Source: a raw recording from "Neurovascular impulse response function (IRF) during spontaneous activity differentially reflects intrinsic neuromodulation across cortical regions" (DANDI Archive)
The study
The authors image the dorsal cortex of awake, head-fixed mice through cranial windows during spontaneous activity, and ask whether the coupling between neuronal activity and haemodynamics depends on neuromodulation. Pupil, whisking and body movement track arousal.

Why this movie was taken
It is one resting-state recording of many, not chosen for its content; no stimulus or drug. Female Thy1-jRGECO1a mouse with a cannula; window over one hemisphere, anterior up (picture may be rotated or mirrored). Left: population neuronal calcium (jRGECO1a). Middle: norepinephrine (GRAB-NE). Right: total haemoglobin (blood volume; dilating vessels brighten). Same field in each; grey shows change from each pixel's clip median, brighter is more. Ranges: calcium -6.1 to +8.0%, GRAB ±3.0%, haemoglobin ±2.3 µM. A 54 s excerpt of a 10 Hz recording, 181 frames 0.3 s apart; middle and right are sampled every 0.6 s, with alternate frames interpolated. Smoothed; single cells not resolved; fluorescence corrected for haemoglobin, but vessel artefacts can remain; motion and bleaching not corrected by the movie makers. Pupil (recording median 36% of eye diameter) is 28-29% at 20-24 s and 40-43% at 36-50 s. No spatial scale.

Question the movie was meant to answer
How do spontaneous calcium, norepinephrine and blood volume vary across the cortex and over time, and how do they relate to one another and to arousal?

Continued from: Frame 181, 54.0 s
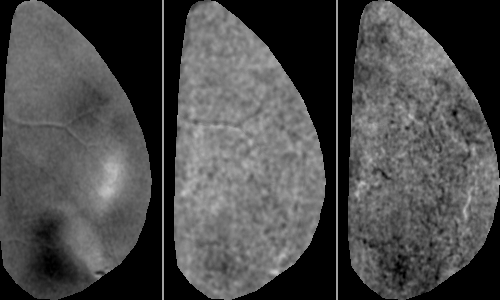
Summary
Cortical neurons fire in shifting patches over shared swings, and blood volume follows them well in some regions and poorly in others. The lateral, probably somatosensory, population bursts at 0.0-0.9 s before blood fills around it; posterior, probably visual, neurons fire from 9.3 s and posterior blood volume peaks at 10.8 s, just after the hemisphere-wide maximum at 10.2 s. The two territories sometimes oppose each other, but more often rise and fall together. Deep pauses interrupt both (5.7-6.0, 30.9, 43.8 s). Blood volume also swings beyond any active patch, falling at 21.0 s with a small pupil and filling anteriorly by 24.0 s. From 34.2 s calcium stays high across the hemisphere as the pupil grows, and only at 36.6 s does GRAB-NE rise, staying high to 39.6 s. Blood volume is lowest at 40.8 s, after GRAB-NE has fallen. A second GRAB-NE rise (42.0-43.2 s) begins together with blood volume, which then falls and rebounds at 45.0 s. Widespread bursts at 50.4 and 51.3 s come without a GRAB-NE surge, and at 54.0 s blood volume is low with GRAB-NE at its median.

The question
The movie answers partly. Calcium is fast and regional, GRAB-NE slower and broad, and blood volume combines local and widespread parts. Across the clip, posterior firing predicts posterior blood volume 0.6 s later (r = 0.50), lateral firing only weakly (0.30), and frontal and medial firing not detectably. Single posterior bursts still fail (14.7, 39.0, 53.1 s). GRAB-NE leads lower blood volume by about 0.6 s overall (r = -0.40), mostly frontally and after 36 s; posteriorly the two rise together. This permits noradrenergic constriction but does not show it: in another mouse of the dataset, a mutant sensor blind to norepinephrine rises about 2% with pupil dilation and also precedes falls in blood volume, and elsewhere widefield GRAB-NE1m resembled GFP (PMC12119086). The GRAB-NE surges here reach only about 1.4%. Large-pupil periods contain those surges, but also troughs (41.4, 45.0 s), and firing still pauses deeply (43.8 s). Movement, residual correction errors and 0.6 s sampling limit the claim, and one excerpt cannot establish that arousal changes coupling.

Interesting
Somatosensory neurons fire and fall silent along a curved rim (30.6-31.8 s; arcs recur at 7.8, 19.5 and 48.6 s). This could be an anatomical border or a wave front. I am confident of the pattern, unsure of its cause; faster imaging registered to whisker-evoked maps, with thalamic silencing, would test it.

GRAB-NE and blood volume have opposite relations across the cortex: they oppose each other frontally and rise together posteriorly (r about -0.45 and +0.45). Regional noradrenergic action is possible, but uneven haemoglobin correction, or posterior firing driving both, is at least as likely. I am fairly confident of the difference, not of its cause; the mutant sensor in these same mice, with adrenergic blockade, would separate them.

Calcium rises about two seconds before GRAB-NE at the pupil's dilation (34.2 against 36.6 s), while recorded body movement is lower than before. In other work noradrenergic axons lead pupil dilation by about a second (PMC5105162), so the order here suggests another drive, perhaps cholinergic, or the earlier brief GRAB-NE rise at 33.6 s. Confidence is low from one event; pairing an acetylcholine sensor with locus coeruleus recording would test it.

